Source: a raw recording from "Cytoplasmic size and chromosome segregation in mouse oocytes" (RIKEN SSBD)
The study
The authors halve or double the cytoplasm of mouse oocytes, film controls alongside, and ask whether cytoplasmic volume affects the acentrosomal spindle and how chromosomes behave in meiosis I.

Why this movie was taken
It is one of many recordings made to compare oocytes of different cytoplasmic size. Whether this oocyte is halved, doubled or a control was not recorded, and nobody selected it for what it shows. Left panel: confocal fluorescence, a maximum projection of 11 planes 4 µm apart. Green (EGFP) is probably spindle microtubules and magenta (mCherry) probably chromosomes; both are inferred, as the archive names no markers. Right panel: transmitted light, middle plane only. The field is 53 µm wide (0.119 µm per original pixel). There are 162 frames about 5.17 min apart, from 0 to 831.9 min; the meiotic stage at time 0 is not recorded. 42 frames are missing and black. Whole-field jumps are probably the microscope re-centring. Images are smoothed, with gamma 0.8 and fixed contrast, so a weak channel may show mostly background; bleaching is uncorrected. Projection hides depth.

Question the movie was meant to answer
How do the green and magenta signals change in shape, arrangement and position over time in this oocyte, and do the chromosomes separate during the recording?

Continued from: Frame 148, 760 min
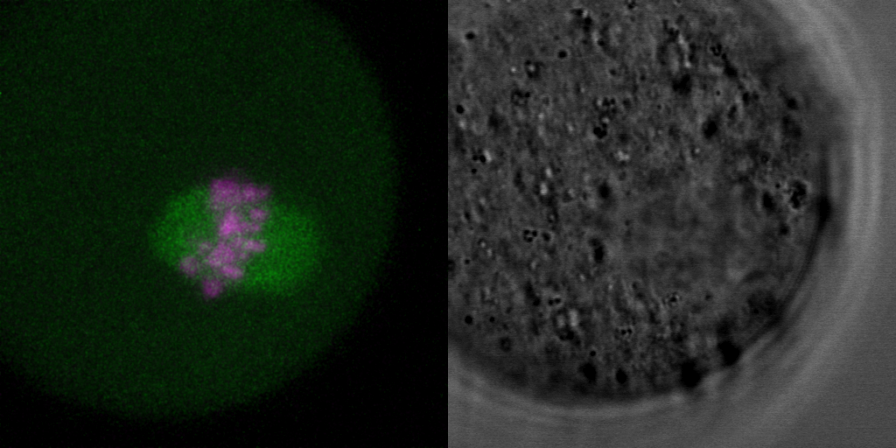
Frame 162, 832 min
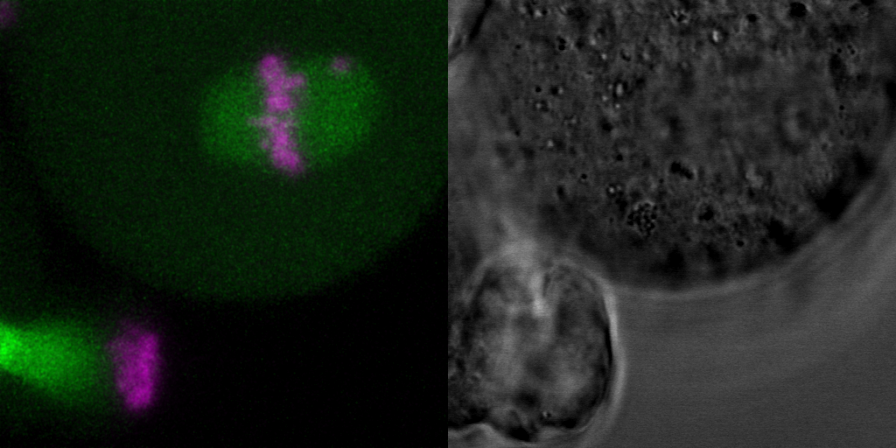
The oocyte ends the recording with its best-formed meiosis II metaphase plate, but with one chromosome outside it. The plate thins by roughly a third, to about 4 µm across most of its chromosomes, while the bipolar spindle stays about 20 µm long. Tighter biorientation probably contributes, though a more edge-on view would also narrow it. One small body projects from the plate's edge into the cortical half-spindle by 801 min, lies close to the plate again at 811 min, then stands 7 to 8 µm away by 822 min and remains there at 832 min. It could be a sister pair losing proper attachment or a single separated chromatid. The rest stay together, so this is not anaphase II; metaphase II arrest fits, but Emi2 activity is not shown.

The bright, tapering microtubule array and compact chromosome set entering below are probably a neighbouring oocyte in late anaphase or telophase I. This oocyte's own polar body dividing is less likely: the lobe is only about 20 µm wide, against roughly 30 µm earlier. Weak chromosome and microtubule signal also enters at the opposite side of the oocyte from 811 min; it could be this oocyte's polar body, but the view is too partial to tell.

Thus chromosome sets separate here in meiosis I, but not in meiosis II.

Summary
This mouse oocyte completes meiosis I and enters meiosis II. A mouse oocyte builds its spindle without centrosomes, normally from acentriolar organizing centres and chromosome signals; motors then sort the microtubules while kinetochores align chromosomes. Here, condensed chromosomes start clustered in nearly diffuse microtubule reporter (0 min), in a small cell about 59 µm across. A microtubule cloud grows by 31 min, and the bivalents spread into a rough ring by 83 min. The cloud becomes a barrel-shaped spindle about 28 µm long by 140 min, which then contracts to about 22 µm by 212 min and comes to lie closer to the cortex. Alignment takes hours, with chromosomes still leaving the plate at 346 and 377 min.

Anaphase I begins between 382 and 398 min. The sets reach about 29 µm apart by 419 min, and the furrow closes around the midzone by 429 min, cutting off a lobe just over half the oocyte's starting diameter, probably a polar body. By 475 min both lobes carry new microtubule balls, without visible nuclear re-formation. The oocyte's ball elongates by 491 min, is clearly bipolar by 672 to 708 min, and carries a thin plate with one outlying chromosome at 832 min. This probably reflects metaphase II arrest.

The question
The movie answers clearly that chromosome sets separate once, in anaphase I: they are together at 382 min, about 20 µm apart at 398 min and 29 µm apart at 419 min. The probable microtubules go from diffuse (0 min) to a cloud (31 to 83 min), bipolar spindle (140 min), pinched central spindle (419 to 429 min), then a second ball (475 min) and spindle (708 to 832 min). The chromosomes go from cluster to ring, plate, two sets and a second plate, which does not divide by 832 min.

Position is answered only partly, because tilt and rolling confound it. Relative to the cell, the first spindle's centre moves outward by about 4 µm between 140 and 289 min, and the spindle then turns parallel to the cortex. The two anaphase sets carry chromosome signal within about 4% of each other at 398 to 408 min, which argues against a gross imbalance. Errors of single chromosomes, abscission and any effect of cytoplasmic volume cannot be judged.

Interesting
1. The oocyte cuts off a lobe about 30 µm across, after its spindle had turned nearly parallel to the cortex (by 320 min) and a one-sided furrow formed (398 min). In other mouse oocytes, spindles near the cortex that do not point at it can divide the cell almost equally if they fail to protrude [PMC6168559]. Here, a spindle over 30 µm long in a 59 µm cell could also place the furrow deep. The large lobe is well supported, the cause is not. Test: image whole cells of different size in 3D while perturbing actin or spindle position.

2. Single bivalents lie about 5 µm off the plate at 346, 362 and 377 min, yet the sets are apart by 398 min. Several misaligned bivalents may be needed to hold the checkpoint [PMC3898714], although one bivalent can delay anaphase in half-size mouse oocytes [PMC3220673]. A displaced bivalent may also be attached well enough to satisfy it. Confidence is moderate for the displacements and low for the mechanism. Test: image kinetochores, Mad2 and securin together.

3. One small chromosome body projects from the meiosis II plate by 801 min and stands 7 to 8 µm out at 822 to 832 min. It could be a misattached sister pair or a prematurely separated chromatid. Its displacement is fairly certain, its identity unknown. Test: count centromeres in chromosome spreads, with live kinetochore labelling.

